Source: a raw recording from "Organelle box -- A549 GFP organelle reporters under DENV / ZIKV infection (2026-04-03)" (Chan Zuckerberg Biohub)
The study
Live A549 human lung adenocarcinoma cells, each well carrying one GFP-tagged organelle marker, were imaged in 3D every 6 h on a spinning-disk confocal under dengue virus infection, Zika virus infection or no infection (two control wells).

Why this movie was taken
It is one field of the dengue well (C3) for the marker PNPLA2, which the record lists as a lipid droplet marker. Nine fields were filmed in this well, nine in the Zika well and 17 in the control wells; fields of one well may overlap and are not independent replicates. Nobody chose this field for what it shows. Left panel: GFP-PNPLA2, maximum projection that may not span the full cell depth, gamma 0.7, fixed contrast, brightest parts can saturate. Right panel: label-free phase, one plane, same field. 0.352 µm per pixel. Only four frames, at 0, 6, 12 and 18 h after the first; filming began a few hours after virus was added (exact time and dose not given). No channel reports which cells are infected. Cells can move, divide or detach unseen between frames. Bleaching, drift and focus are uncorrected.

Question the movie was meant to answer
Do the GFP-PNPLA2 signal and the cells' appearance in phase change over 18 h in the dengue-infected well, and if so how?

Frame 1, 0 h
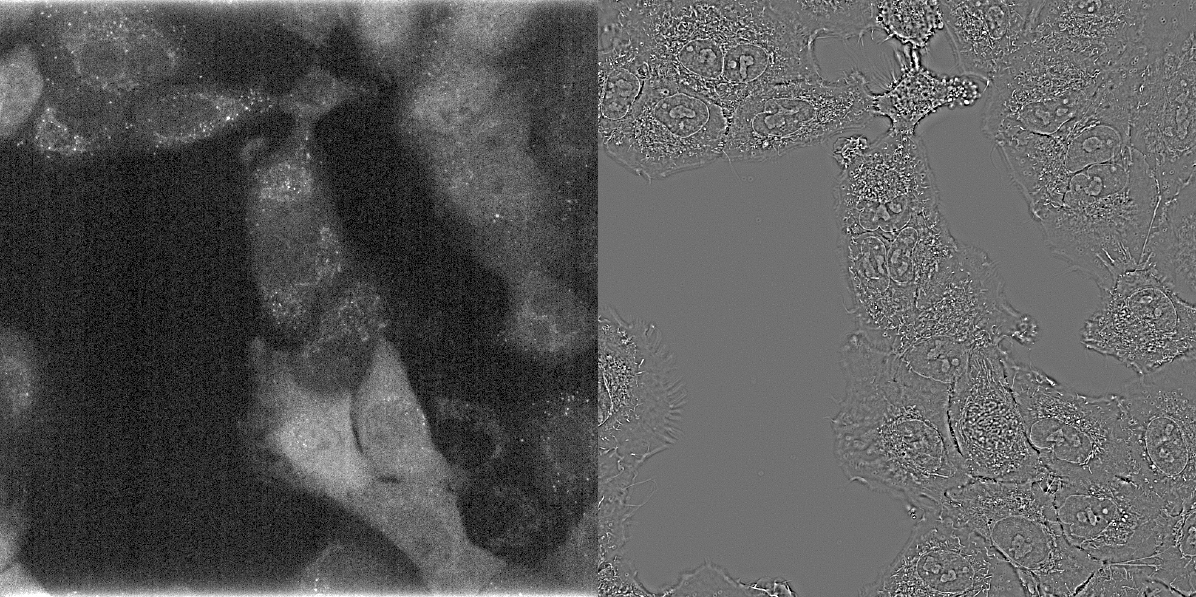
These A549 cells store fatty acids as triglyceride in lipid droplets, which bud from the ER. PNPLA2 (ATGL) makes the first cut in that triglyceride, releasing fatty acids for β-oxidation and membrane synthesis. It works at the droplet surface, where ABHD5 activates it and perilipins control its access, while the rest of the pool can sit in the cytosol or ER. GFP-PNPLA2 therefore reports where the lipase is, not how fast it works. In other studies, dengue capsid binds lipid droplets [PMC2760139] and infection triggers lipophagy, whose fatty acids fuel replication [PMC3185800]. The experiment asks whether the lipase or cell health shifts as infection proceeds.

A few hours after virus addition, the lipase's distribution differs from cell to cell. Some neighbours carry a strong, diffuse pool with only a few puncta, while dimmer cells hold small puncta scattered through the cytoplasm or gathered around or to one side of the nucleus. The puncta are probably droplet-bound lipase, though autofluorescent lysosomes could contribute where signal is weak. The difference may reflect expression level or lipid load; it cannot be read as infection.

Most cells look healthy in phase: spread, with smooth oval nuclei, distinct nucleoli, organelles dispersed through the cytoplasm and thin lamellae facing open gaps. Only one or two nuclei are notched. Two small, dense, granular cells, joined by thin strands, lie between two groups; they may be recently divided daughters, or cells that are stressed and retracting.

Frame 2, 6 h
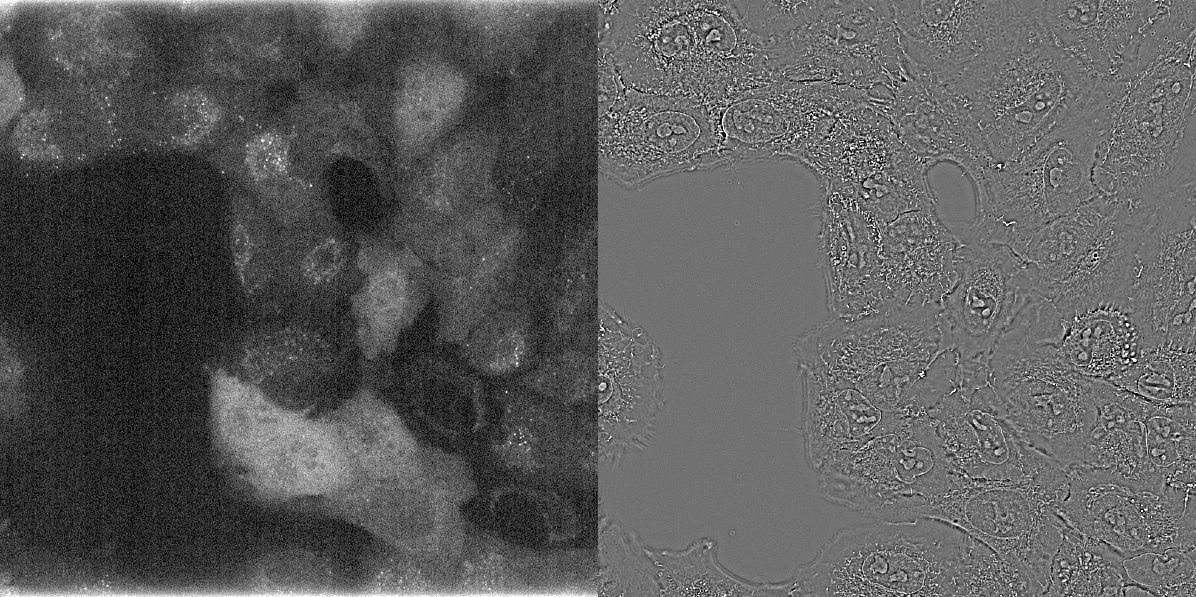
The cells are closing their monolayer, which argues against widespread cytopathic damage so far. The central chain and the group beside it have met across the channel that separated them, leaving only a small oval gap, while the larger open space has shrunk by about a fifth and persists. Spreading and migration, probably driven by actin-rich lamellae, would suffice; division may add cells, but the 6 h interval hides it. The two dense, strand-linked cells are no longer recognisable, and spread cells occupy their place. Respreading, as daughters do after division, would fit, so the suggestion of stress remains unproven. A compact, coarsely granular cell with a beaded rim stands out within the joined sheet. It may be the cell that stood at the far side of the channel, now contracted, and its cause is unknown. A few nuclei, including its own, are notched beside granular cytoplasm.

The lipase shows no common shift. A strongly expressing pair in the central group keeps a mostly diffuse pool, with fewer obvious puncta and faint dark spots that may be nucleoli, while several dim cells hold puncta clustered over or ringing the nucleus. Probably the perinuclear puncta are droplet-bound lipase, but cell rearrangement and focus could explain the changed patterns as easily as lipid remodelling by dengue.

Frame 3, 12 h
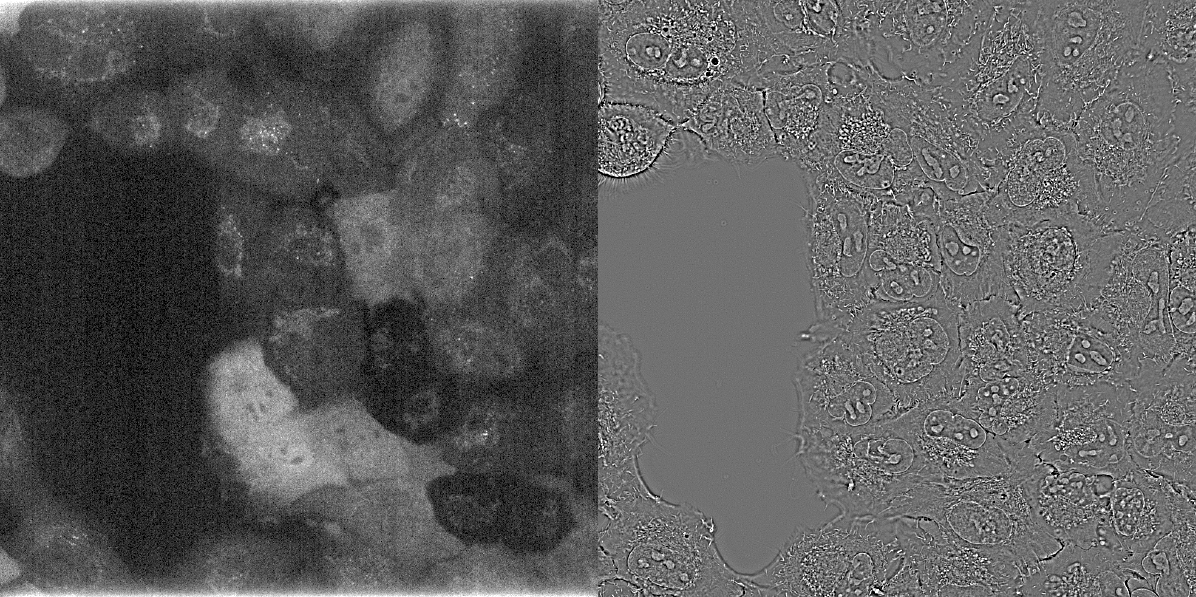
Inside many cells the organelles are now gathering beside the nucleus, and the nucleus is bending around them. By eye about a third of the clearly outlined nuclei are notched, kidney-shaped or lobed, where nearly all were smooth ovals at 0 h, and a dense granular mass often sits in the hollow. Flaviviruses, dengue included, concentrate ER into large perinuclear replication compartments [PMC10754076], so infection could do this. Crowding, or a normal gathering of organelles around the centrosome, could also deform nuclei; nothing here marks infected cells.

The lipase partly follows. In several dim cells its puncta form compact clusters over the granular masses, and one cell's patchy juxtanuclear band lies along such a mass. That places the signal among crowded droplets or ER but does not show new binding. The brightest pair keeps a diffuse pool with dark spots matching nucleoli in phase, so some soluble GFP signal probably lies within the nuclei, though the projection also adds cytoplasm above and below.

The cells are still filling space: they have sealed the oval gap and pushed further into the larger clearing. Two very dim cells at 6 h appear to be replaced by two pairs of smaller dim neighbours, consistent with daughters inheriting low expression, although no mitosis was caught. The coarsely granular cell is no longer recognisable and may have respread. At the clearing's corner a rounded cell trails fine fibres; this could be mitotic rounding, migration or stress. A binucleate cell has gained a few dark round inclusions, possibly large lipid droplets.

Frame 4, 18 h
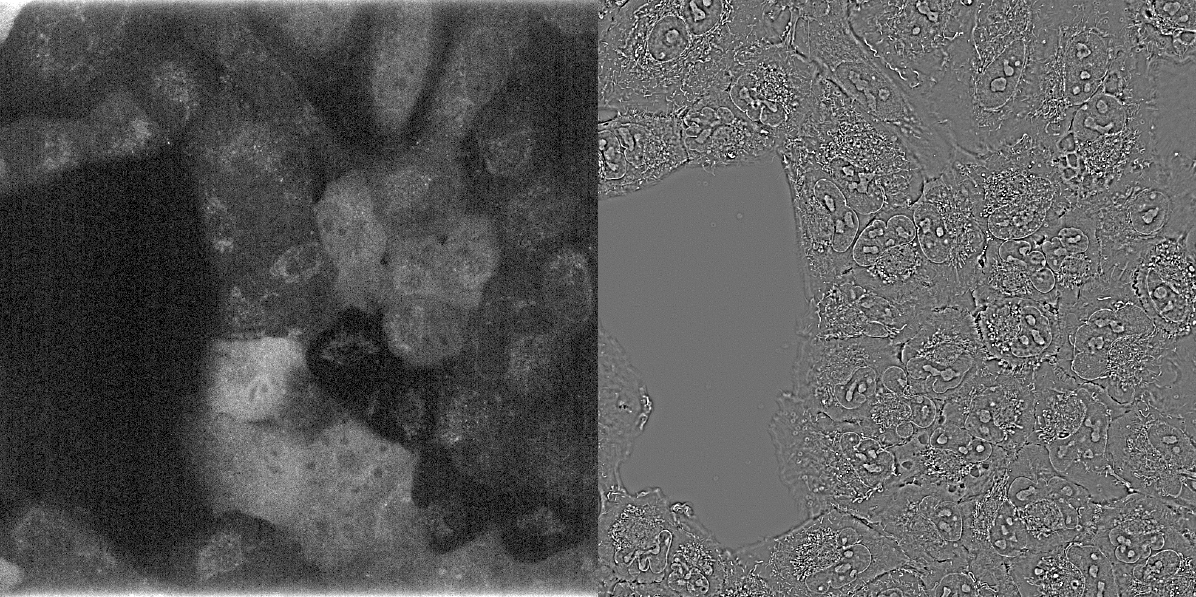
Nuclear deformation has become the clearest change in these cells. By eye roughly half of the clearly outlined nuclei are now kidney-shaped or several-lobed, some with small separate lobes, and many curve around a dense juxtanuclear mass of organelles. In three uninfected fields at the same time perhaps one nucleus in five looks like this, even where the sheet is fully confluent, so crowding alone explains it less well. A perinuclear viral replication compartment is a plausible cause, since related viruses gather their replication vesicles on one side of the nucleus in A549 cells [PMC13288479]. Two other fields of the dengue well overlapped the control range, however, and no label identifies infected cells, so this stays a guess.

The lipase has no location common to all cells, but in dim cells it remains in patches or rings beside the nucleus, often over the organelle mass, and the upper cells' bright puncta are less distinct. One strong expresser has become compact, while its neighbours form a wide, dimmer diffuse area with dark nucleolar spots. The group's summed signal barely changed and the field did not dim overall, so spreading or division fits better than bleaching or loss of protein.

The cells show no widespread rounding or loss. Flat cells fill the clearing's corner where the rounded cell stood, though its identity is lost. A broad lamella has advanced some 6 to 10 µm, while the cell opposite has drawn back by 5 to 9 µm, so the clearing persists. A few cells are compact with ragged rims, and one edge holds a cluster of clear compartments that could be vacuoles or gaps between cells.

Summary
A549 cells store triglyceride in lipid droplets, and PNPLA2 starts its breakdown at the droplet surface. GFP-PNPLA2 shows where the lipase is, not its activity. At 0 h, some cells held a strong diffuse pool, while dimmer neighbours held puncta scattered through the cytoplasm or around the nucleus, probably droplet-bound lipase. By 6 h the cells had closed most of the channel between two groups, and by 12 h they had sealed the remaining oval gap. The larger clearing shrank from about 10,000 to 6,200 µm² in view but stayed open at 18 h. Spreading, migration and probably division contributed, although no mitosis was caught. Within the cells, organelles gathered beside the nucleus and nuclei that were smooth ovals at 0 h became notched or lobed in about a third of cells at 12 h and roughly half at 18 h. The lipase remained a cell-by-cell mosaic: strong expressers stayed mostly diffuse, while in dim cells it lay in perinuclear clusters or patches, often over the gathered organelles. Two dense granular cells (0 h), a granular cell (6 h) and a rounded cell (12 h) could not be followed with certainty.

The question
Yes, both change, though the cause is open. In phase, the cells crowded together and closed gaps, their organelles clustered beside the nucleus and many nuclei became kidney-shaped or lobed, without widespread rounding or loss by 18 h. In the lipase channel, scattered puncta in the upper cells gave way to perinuclear clusters at 6 and 12 h and fainter patches at 18 h, and the bright lower group became broader and dimmer at 18 h with little change in its summed signal. Overall brightness was stable, so bleaching is not a good explanation. No redistribution was common to all cells. Uninfected fields also closed their gaps, so gap closure is ordinary growth. Lobed nuclei were fewer in three control fields (perhaps one in five), but two other dengue fields overlapped that range and the counts are by eye. The movie therefore cannot assign the change to dengue: infected cells are unmarked, and the nuclear change could vary between fields.

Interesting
1. Nuclei bend around a dense juxtanuclear organelle mass (12 and 18 h). Dengue and Zika concentrate ER into perinuclear replication compartments [PMC10754076], which could indent the nucleus; crowding or normal centrosomal clustering could too. Confident of the pattern, low to moderate confidence in a viral cause. Test with a dsRNA or dengue antigen stain, an ER marker and a nuclear dye, scoring nuclear shape blind in all dengue and control fields.

2. Strong expressers contain diffuse signal with dark spots matching nucleoli (faint at 6 h, clear at 12 and 18 h). Some tagged protein, or a cleaved GFP fragment, may enter the nucleus. Moderately sure of the pattern, unsure of its cause, since the projection adds cytoplasm above and below. Test with single optical sections, a nuclear dye and a blot for free GFP.

3. Puncta are conspicuous mainly in dim cells, and very dim cells appear as adjacent pairs at 12 and 18 h. Droplet binding sites may saturate in strong expressers, or bright diffuse signal may hide the puncta; the pairs may be sisters that inherited low expression. Moderately sure of the pattern, unsure of the mechanism. Test with a spectrally separate droplet dye, graded PNPLA2 expression, untagged cells to exclude autofluorescence, and imaging every 10 minutes to trace lineages.

